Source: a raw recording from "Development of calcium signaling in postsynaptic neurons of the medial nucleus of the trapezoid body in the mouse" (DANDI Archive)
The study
The medial nucleus of the trapezoid body (MNTB) is an auditory brainstem relay of glycinergic neurons, each driven by a giant glutamatergic synapse, the calyx of Held. The authors imaged calcium in brainstem slices from mice aged one day to three weeks, spanning hearing onset at about day 12, while giving transmitter receptor agonists or trains of electrical stimuli.

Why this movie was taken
It is one of many recordings made to compare calcium signalling across ages. This slice is from a postnatal day 7 mouse, sex not recorded, in the electrical-train set (the attached analysis lists 10, 50 and 100 Hz; which apply here, and when, is not stored). Widefield GCaMP fluorescence brightens as calcium rises. Left: fluorescence at fixed contrast, not corrected for bleaching or motion. Right: dF/F against each pixel's running 40 s median after linear detrending, from -0.8% (black) to +2.5% (white), dark grey meaning no change; slow or lasting changes are suppressed. Paired light and dark edges there suggest movement; horizontal bands or uniform shifts may be optical. The clip runs 0 to 356.2 s in 179 frames, about 2 s apart, each averaging two raw frames, with pixels binned 3x3. Brief events may be blurred. Scale not recorded. The recording was not chosen for its content and may be uneventful.

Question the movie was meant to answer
Does calcium change in MNTB cells at this age when electrical trains are given, and if so, when, where and by how much?

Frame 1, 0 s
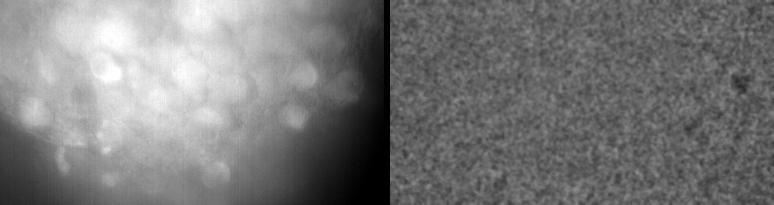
The MNTB principal neurons, the rounded cell bodies packed through this slice, are glycinergic relay cells, each normally driven by one calyx of Held. At P7, days before hearing onset, the calyx is known from other work to be already large but still maturing, with broader presynaptic spikes, slower glutamate receptor currents and a substantial NMDA component. In a train, each presynaptic spike releases glutamate and AMPA receptors depolarise the neuron. Calcium can then enter through NMDA receptors, voltage-gated channels and any calcium-permeable AMPA receptors, while pumps, exchangers and stores clear it. The trains test whether this entry outpaces clearance, and in which cells, since only neurons whose input axons are recruited should respond.

The population now looks quiet: dF/F is nearly uniform, with no soma standing out bright. Resting GCaMP fluorescence differs greatly between cells, and one soma has an intense crescent beside a dimmer interior, probably indicator-filled cytoplasm around the nucleus. This brightness mixes expression, depth and resting calcium, so it does not identify active cells. One soma at the edge of the cell group sits below its own running median, so its calcium may be higher in the coming seconds, although baseline fitting at the start of the record could also produce this.

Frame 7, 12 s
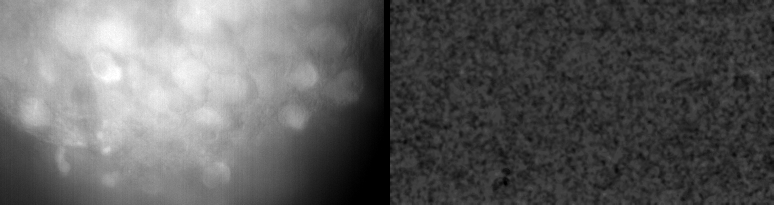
The MNTB neurons show no train-like response over these 12 s: no soma brightens sharply and then decays as calcium is cleared. Either no effective train has arrived yet, or any calcium entry is too small or brief to resolve here; the frames cannot separate these.

The one large change is shared by everything. Between 10 and 12 s, dF/F falls by roughly half a percent over somata, neuropil and the dim margin alike, to about the no-change level. Neurons with separate calyces would not drop so evenly, so this is probably a change in illumination or the baseline.

The edge soma noted earlier stays darker than its surroundings through 4 s, then blends in by about 8 s without overshooting. That could be a slight calcium rise, but drift fits as well. A small bright body at the lower margin of the cell group shows paired light and dark edges from about 4 s, suggesting a slight shift rather than signalling.

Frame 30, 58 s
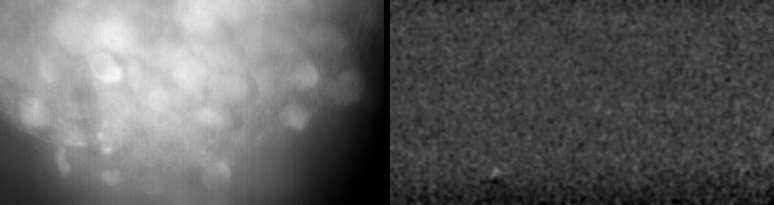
The MNTB neurons stay at rest through 58 s, with no soma rising above its neighbours in dF/F. If a train was delivered, it did not raise somatic calcium enough to show at the sampled moments, though a transient lasting a few seconds could fall between them. The stimulus times are unknown, so this silence does not show that P7 synapses fail.

The whole field brightens and dims together, highest near 42 s and lower again by 50 s, and the lower edge darkens as a band at 58 s. Cells, neuropil and dim margin share these shifts, which makes them probably optical.

Only the small body at the lower margin changes locally. Its light and dark patches swap places and it looks more two-lobed by 58 s, so it is probably moving or changing shape, perhaps as a loose or damaged cell fragment, although a calcium change there cannot be excluded. The edge soma stays at baseline, so its early dimness was more likely drift or baseline fitting.

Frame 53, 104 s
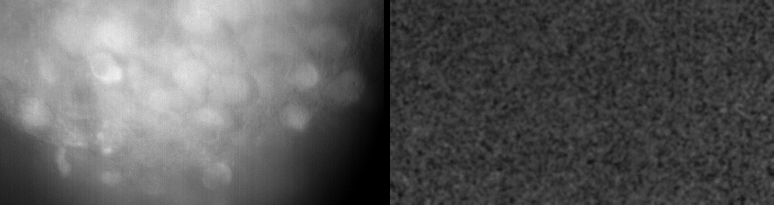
The MNTB neurons are still at rest through 104 s: no soma, including the one with the intense cytoplasmic crescent, brightens in dF/F apart from its neighbours. Resting calcium therefore seems stable on this timescale, though a slow drift would be removed by the running baseline and a brief transient could fall between sampled moments. Quiet between trains is plausible. Before hearing onset, MNTB activity in the intact animal is known to come largely from spontaneous bursts generated in the cochlea, and a slice is cut off from that drive, so synchronous calcium rises would probably need the electrode.

Somata, neuropil and dim margin dip together at 80 s, rise at 88 s and fall again by 104 s, a shared flicker that is more likely optical than synaptic. The small body at the lower margin is faintly brighter at 80 s, darker at 96 s and blended in by 104 s; this reversal again suits slight movement better than a calcium transient.

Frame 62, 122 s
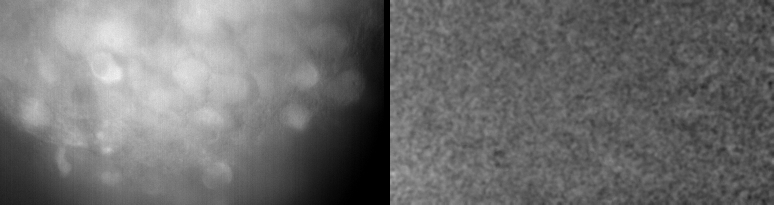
The tissue now gives what is probably its first response to a train: a diffuse brightening in which no soma stands out. After a shared low at 118 s, fluorescence climbs through 120 and 122 s to about 0.4% above baseline on average. It reaches nearly 1% in the dim margin near the small lobed body, but only about 0.1 to 0.5% over the somata. The average rise is hardly larger than the usual shared flicker. The difference between that margin and the cell group, which the flicker barely touches, nevertheless grows clearly beyond its earlier scatter. In the same frames the slice starts to move, by 1 to 2% of a soma diameter toward the interior of the cell group.

A second recording from this animal, also in the train set, brightens at the same time after its start, so a train beginning near 120 s is likely although its time is not stored. Calcium entering axons, dendrites or glia outside the focal plane would give such a soft gradient. A change in light scattering or focus is the main alternative, so the responding compartment cannot be named.

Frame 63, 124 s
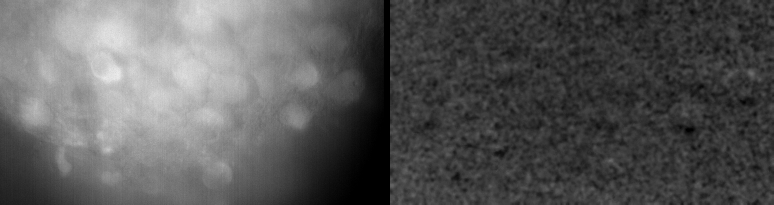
The probable train response is fading, but not evenly. The field as a whole drops by about half a percent in one 2 s step, to just below baseline. The dim margin near the small bodies, where the glow was strongest, still keeps an excess of roughly 0.3% over the cell group compared with before 120 s. A shared dip, of the size of the ordinary flicker, has therefore probably fallen on top of a slower decay, and the sudden drop does not argue against calcium. No soma holds extra brightness, so recruitment of particular MNTB neurons remains unproven.

The slice has moved a little further, to about 2% of a soma diameter from its position at 118 s. This explains the dark patches along the lower edges of a soma near the edge of the cell group and of the small marginal bodies, and the light spot above a dark one on the outermost dim soma. Movement that begins with the glow could be caused by the stimulus, for instance through the electrode or swelling of active tissue, although perfusion is also possible.

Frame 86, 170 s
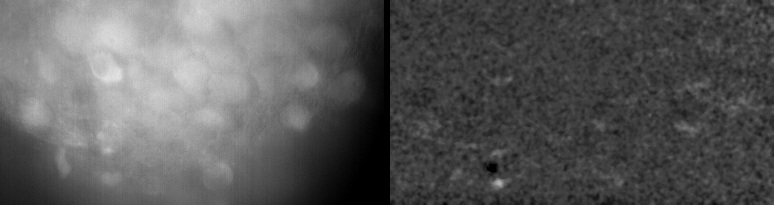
The MNTB neurons return to rest after the probable response near 120 s, and the slice relaxes. The excess brightness of the margin over the cell group is almost gone by about 128 s, and no new cell-specific rise follows. From 124 to 170 s the tissue drifts slowly back, by about 2% of a soma diameter, which roughly undoes the shift.

By 170 s light crescents lie along the lower edges of the soma with the bright cytoplasmic crescent, several edge somata and the marginal bodies. Calcium entry should fill somata rather than mark the same side of each, and the direction fits the backward drift. The drift is much more gradual than the crescents, however, so the running baseline probably exaggerates them.

The small marginal body changes earlier and more strongly. A light spot at its upper side appears by 148 s, strengthens at 154 s, then turns dark by 162 s while its lower side brightens, and the pair persists at 170 s. This suits a body moving or changing shape, though a brief calcium rise at 148 to 154 s cannot be excluded. The alternating whole-field brightness remains probably optical.

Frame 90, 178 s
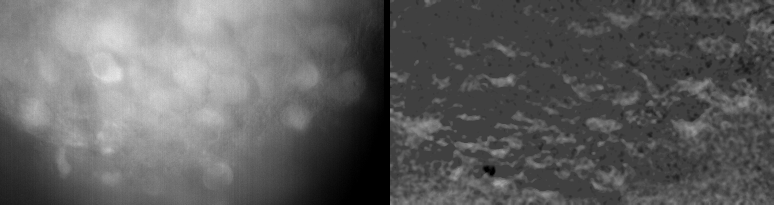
The MNTB neurons stay quiet until about 176 s, and at 178 s the dim margin near the small bodies begins to brighten. It gains 0.3 to 0.5%, against about 0.1 to 0.2% in most somata. This resembles the beginning of the event near 120 s, although one frame of so small a rise is weak evidence for a train.

The light lower edges that strengthen in dF/F on the crescent soma, edge somata and thin strands look like a slow creep, but the cells in the fluorescence image stay within about 0.3% of a soma diameter from 170 to 178 s. A baseline centred on each moment can create such edges while cells barely move, so they are probably not real displacement. The broad brightening of the soma nearest the marginal bodies has the same explanation: it does not rise relative to its immediate surroundings, so calcium there is unsupported.

The marginal body keeps its dark and light halves, the dark part dividing into two lobes by 176 to 178 s, which suits a change of shape or position. The smooth grey at 178 s marks pixels equal to their own running median, not quieter neurons.

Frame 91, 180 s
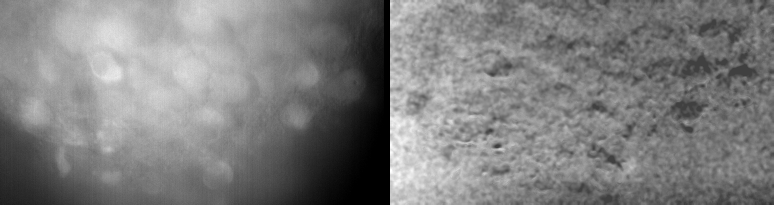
The tissue now responds strongly, probably to a train. In one 2 s step fluorescence rises to about 1.2% above its level before 178 s. The rise exceeds 2% in the dim margin near the small bodies, is about 0.7 to 1.7% over somata, and is smallest in the edge somata on the opposite side. A second recording from this animal brightens abruptly at nearly the same time, which makes chance illumination flicker unlikely.

Two soft spots also begin to exceed their surroundings, by roughly 0.2 to 0.4%. One lies within the cell group about one and a half soma diameters from the crescent soma; the other lies beside a dim soma at the lower margin. Neither has a dark partner edge, so local calcium entry into cells or dendrites slightly out of focus is plausible. The in-focus somata do not exceed their neighbourhood, as expected if much of the light comes from other depths and adds proportionally less to bright cells.

The slice jumps by about 3% of a soma diameter toward the interior of the cell group. The flat, darker patches on edge somata are pixels matching their running median, so they do not show unresponsive cells.

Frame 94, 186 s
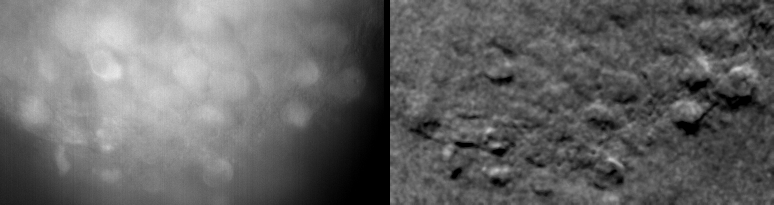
The probable train response peaks and starts to decay. The diffuse rise is largest at 182 s, about 1.4% on average, and falls below 1% by 186 s. The two soft spots peak with it, each about 0.5% brighter than its surroundings at 182 s, and have nearly faded by 186 s. A rise within about 4 s and a decay over several seconds at fixed places in the tissue is what calcium entry and clearance would give, and movement alone explains it poorly. The spots are blurred, so they may be out-of-focus somata or clusters of processes.

The slice moves further as the glow peaks, reaching about 10% of a soma diameter at 184 s, after which it begins to ease back. This displacement makes the dark lower crescents and light upper sides on the crescent soma, edge somata, a thin strand and the marginal bodies. It is smallest near the margin with the strongest glow and about half as large again at the opposite edge, so the tissue rotates or deforms as well as shifting. Activity-related swelling or the electrode could cause this.

The edge somata opposite the marginal bodies look up to 1% brighter, but with the cells aligned they rise no more than their surroundings.

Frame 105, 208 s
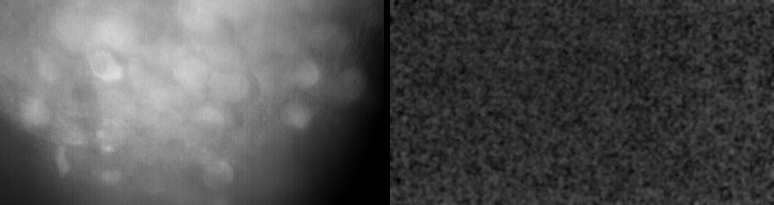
The MNTB tissue recovers from the probable train response. The residual glow falls from a little under 1% at 186 s to about half that or less by 190 s and is small by 200 s, in somata, neuropil and margin alike, while the two soft spots return to their earlier level by about 190 s. Clearance of calcium by pumps and exchangers would suit this course of a few seconds to about 10 s. No new rise stands out at 204 or 208 s.

The slice relaxes more slowly than the light decays. By 208 s it has recovered a little under half of its displacement, moving back smoothly. The dark lower edges and light upper sides are nevertheless weak by 194 s and absent by 204 s, so their disappearance mainly shows the running baseline adopting the new position rather than a full mechanical recovery. The contrast between a quick optical decay and slow movement also suggests that the glow was not produced by displacement alone. The even dip of about 0.3% at 208 s, across cells, neuropil and margin, again looks optical.

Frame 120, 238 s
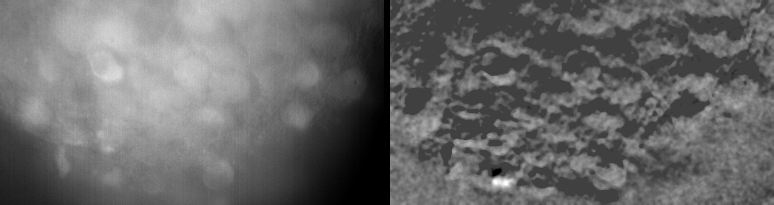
The MNTB neurons stay at rest from 208 to 236 s while the slice continues a slow recovery, easing back by about 2% of a soma diameter. At 238 s two things change together: the dim margin near the small bodies brightens by about 0.5%, more than the cell group, and the backward drift halts and turns. The same combination marked the earlier events, so another train may be starting.

From 224 s light lower edges strengthen in dF/F on the crescent soma, a strand and many somata, but the cells themselves move by less than 1% of a soma diameter from 220 to 236 s. The edges are therefore probably produced largely by the centred running baseline and do not show a second creep. The soma nearest the marginal bodies looks broadly brighter from 228 s, yet it does not rise relative to its immediate surroundings, which weakens the case for calcium there.

The small marginal body gains a weak dark-light pair at 218 s that becomes intense by 232 s. Its outline changes relative to the tissue, so it is moving or changing shape by itself. The smooth grey at 238 s again marks pixels at their running median.

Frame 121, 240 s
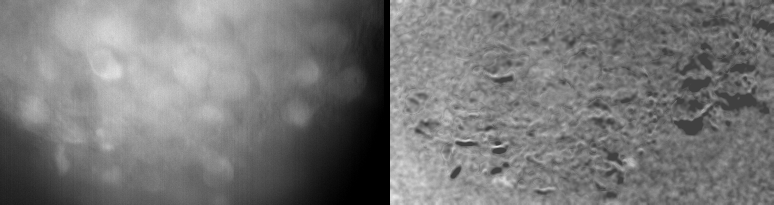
The tissue responds again, probably to a third train about 60 s after the second and 120 s after the first. Fluorescence rises to about 1% above its level before 238 s. It is highest, near 2%, in the dim margin by the small bodies and lowest, about 0.3 to 0.6%, in the edge somata opposite. The same two soft spots seen at 180 to 182 s brighten once more, each by about 0.4% over its surroundings. Repetition at the same places, without dark partner edges, is the best evidence here for local calcium entry, although their blur hides whether they are somata or processes. A second recording from this animal also brightens at this time.

The slice jumps in the same step by about 7% of a soma diameter, again toward the interior of the cell group. This leaves the crescent soma with a thin light rim and a dark patch beneath it, with similar dark edges on other somata, a strand and the marginal bodies. Flat patches on some edge somata are pixels at their running median, so they do not show that those neurons failed to respond. In-focus somata do not exceed their surroundings.

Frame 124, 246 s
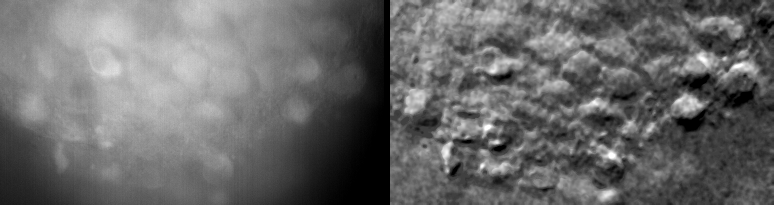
The diffuse response holds while the slice is carried further. With the cells aligned, the tissue remains roughly 0.8 to 1.2% above its earlier level from 242 to 246 s, whereas the two soft spots fade first: the one at the lower margin within about 4 s, the one inside the cell group by 246 s. Local calcium may therefore be cleared while other sources outside the focal plane keep the general glow up, although refocusing could also prolong it.

The displacement reaches about 18% of a soma diameter at 244 s, in the same direction as at 180 to 184 s and almost twice as far, and it varies across the field from about 14 to 22%. It produces the light upper sides and dark lower edges on somata across the cell group, strands and marginal bodies. Movement that grows from event to event suggests a stimulus of rising strength or rate, or tissue that has become less firmly held.

The edge soma opposite the marginal bodies looks 1 to 2% brighter across most of its body, above a deep dark crescent. Once aligned, it brightens by less than 1% and no more than its surroundings, so most of that apparent rise is displacement.

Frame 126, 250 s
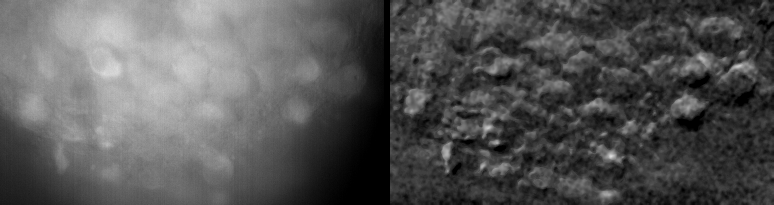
The diffuse response decays from 246 to 250 s. With the cells aligned, the tissue falls from about 1% to roughly 0.3% above its level before the event, slowly to 248 s and then faster. Clearance of calcium would suit a fall over several seconds in somata, neuropil and margin, and the second recording from this animal also declines at this time. Part of the last step is probably the shared flicker, so the decay time cannot be read precisely.

The slice recovers much less, by only about a tenth of its displacement. Dark lower edges therefore persist on the opposite edge soma, the crescent soma, a strand and the marginal bodies. The soma nearest the marginal bodies and the edge soma opposite stay brighter in dF/F than their surroundings, but neither exceeds its immediate surroundings more than before the event once movement is followed. That residue is probably displacement rather than calcium remaining in those two neurons.

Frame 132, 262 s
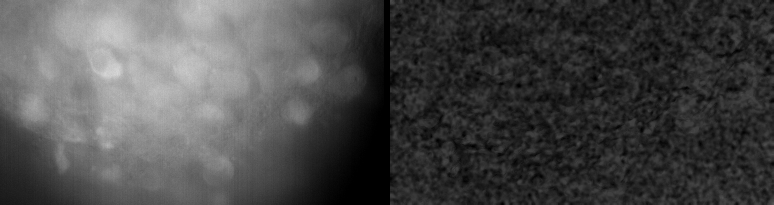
The MNTB neurons show no new calcium rise from 250 to 262 s, and what remains of the response near 240 s disappears. No soma holds brightness longer than its neighbours, so no slow clearance in particular neurons can be distinguished. From 258 to 262 s cells, neuropil and dim margin fall together by about 0.5%, probably optically.

Dark lower edges and light upper sides weaken together on the crescent soma, the opposite edge somata, strands and marginal bodies, and are essentially gone by 260 s. The cells themselves are far from recovered: by 262 s they have returned only about 30% of the way from their furthest position and are still moving back. The edges vanish mainly because the running baseline adopts the new position, with relaxation adding a smaller part. The soma nearest the marginal bodies, whose dF/F fades in step with the rest, therefore gives no separate evidence of calcium.

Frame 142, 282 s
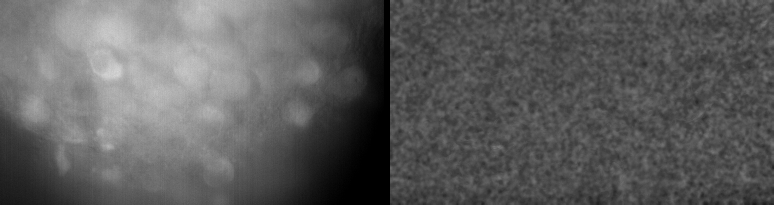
The MNTB neurons stay at rest from 262 to 282 s: no soma rises and then decays apart from its neighbours, including the crescent soma and the soma nearest the marginal bodies. At 266 s some edge somata look marginally lighter than their surroundings, but this is gone by 268 s and is no larger than the flicker, so it is not a response.

The slice is still relaxing. It slides back by about 4% of a soma diameter over these 20 s, so the absence of paired edges in dF/F does not mean it is still; the running baseline hides movement this smooth. Slow elastic recovery after the jump at 240 s would explain it.

Cells, neuropil and dim margin alternate together, low at 262, 268 and 276 s and higher at 266, 272 and 282 s, by 0.3 to 0.5%. This shared flicker is probably optical. A response like those near 180 and 240 s would be obvious in this stretch, so probably no train arrived, although a weak one could be missed.

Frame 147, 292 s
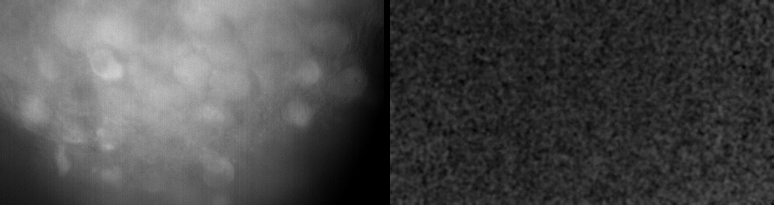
The MNTB neurons stay at rest from 282 to 292 s, with no soma rising and decaying apart from its neighbours. The main change is a shared fall. After small flicker from 282 to 290 s, dF/F drops by roughly 0.4% in the single step to 292 s across somata and neuropil, and somewhat less toward the dim margin on the side of the opposite edge somata. Independent neurons would not clear calcium together from an unraised level, so a dip in illumination or background light is more likely than a loss of calcium.

The slice is nearly steady, its slow recovery amounting to less than 1% of a soma diameter in this interval. At 292 s the soma with the cytoplasmic crescent may carry a faint light arc with dark spots beside it, but it is close to noise and no matching displacement accompanies it.

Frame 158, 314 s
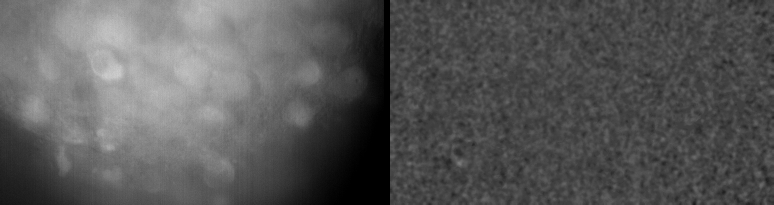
The MNTB neurons remain at rest from 292 to 314 s: no soma, including the one with the cytoplasmic crescent, rises and decays apart from its neighbours. Its faint arc at 292 s does not develop into a lasting edge, so it was noise or a very slight shift.

No fourth event comes at 300 s. The slice continues its slow recovery without a jump, the margin near the small bodies does not brighten relative to the cell group, and the two soft spots stay at rest. A rhythm driven by perfusion should have continued, whereas three events a minute apart followed by silence suit a protocol of three trains. This strengthens, without proving, a stimulus link for the events near 120, 180 and 240 s.

Cells, neuropil and dim margin recover by 294 s, dip together by about 0.4% at 302 to 304 s and recover again, which is probably optical, as is the dark lower band at 306 s. The small marginal body alone changes locally, gaining a weak dark-light pair by 314 s, probably from slight movement or a change of shape.

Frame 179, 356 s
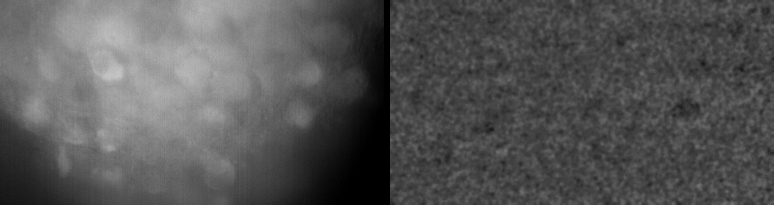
The MNTB neurons end the recording at rest: from 314 to 356 s no soma, including the one with the cytoplasmic crescent, rises and decays apart from its neighbours. The marginal body's weak pair is gone by 320 s. Cells, neuropil and dim margin are slightly high together at 316 to 320 s, low by about 0.3% at 328 to 334 s and again at 340 s, and then recover, again probably optical.

At 356 s one bright edge soma opposite the marginal bodies looks locally darker in dF/F, but with movement followed it changes by no more than about 0.1% against its surroundings, so falling calcium is unsupported. The slice is still drifting and ends about 10% of a soma diameter from where it began.

Overall, this P7 slice gives no response confined to a single in-focus soma. It does give three diffuse brightenings near 120, 180 and 240 s, each with a tissue shift, and two small local spots that brighten at the second and third. These are probably train responses, with calcium entry the likeliest cause of the repeated spots and an unidentified source for the wider glow.

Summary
Each MNTB principal neuron normally receives one calyx of Held. During a train, glutamate depolarises the neuron, and before hearing onset calcium is known to enter through NMDA and calcium-permeable AMPA receptors and, when the neuron fires, through voltage-gated channels [PMC7689866]. Pumps and exchangers then clear it.

Here the tissue brightened three times, at 120 to 122 s, 178 to 182 s and 238 to 246 s. Average rises were about 0.4%, 1.4% and 1.1%. Each was strongest in the dim margin near the small bodies, up to about 2.5%, and faded over several seconds to about 10 s. At the second and third events two soft spots in fixed places rose a further 0.4 to 0.5% and decayed within about 4 to 8 s.

The slice moved with each event, by about 2%, 10% and 18% of a soma diameter in the same direction, unevenly across the field, and recovered slowly. At 356 s it was still about 10% of a soma diameter from its starting position. The dark-light edges on somata came from this movement. The edges just before each large jump were largely a running-baseline effect, because the cells hardly moved then.

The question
Probably yes, near 120, 180 and 240 s, although the stimulus times are not stored. A second recording from the same animal, in the same train set, brightens at the same three times, far more strongly at the last two (about 9% over the field), with its own local bright spots and shifts at the second and third events. Nothing happened here at 300 s. Three trains a minute apart would explain this better than flicker or perfusion.

Where is less certain. The two repeated spots are the best evidence for local calcium entry, but they are blurred and could be out-of-focus somata or processes. The wider glow may be calcium in axons, dendrites or glia outside the focal plane, with light scattering or refocusing contributing. In-focus somata brightened by about 0.3 to 1.7%, but no more than their surroundings, so a response of their own is not shown. Apparent rises of 1 to 2% in edge somata near 244 s were mostly displacement. These percentages include camera and background light, so they understate the change in indicator fluorescence. Which frequency came when is unknown, and nothing here shows that P7 synapses fail.

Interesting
1. The tissue moves when it responds. The displacement grew from event to event, peaked up to about 4 s after the local spots and recovered more slowly than the light. Stimulated slices are known to change their light scattering, generally attributed to swelling of neurons and glia [PMC3585794], so activity-related swelling is possible; electrode movement could also deform the tissue. Confidence in a stimulus link is moderate to high, but in swelling low. Stimulus logs, then blocking sodium channels or glutamate receptors, would test this: a mechanical electrode effect should survive the block.

2. The two spots responded to the second and third events but not detectably to the first. A threshold in train frequency, or summation of calcium at higher rates, could explain this; so could a first response too small to resolve. Confidence is low. Focusing on these spots with confocal imaging during 10, 50 and 100 Hz trains would test it.

3. The soma with the cytoplasmic crescent keeps a dimmer interior throughout, probably an off-centre nucleus that excludes GCaMP. Confidence is moderate. More evenly filled neighbours may be out of focus or have indicator in the nucleus, which can signal altered calcium handling. A nuclear stain with confocal sections would test this.

4. A small marginal body changed shape by itself near 148 to 178 s and 218 to 232 s. It could be a loose fragment, a damaged process or a mobile glial cell; confidence is low. Microglial and viability markers with z-stacks would distinguish these.

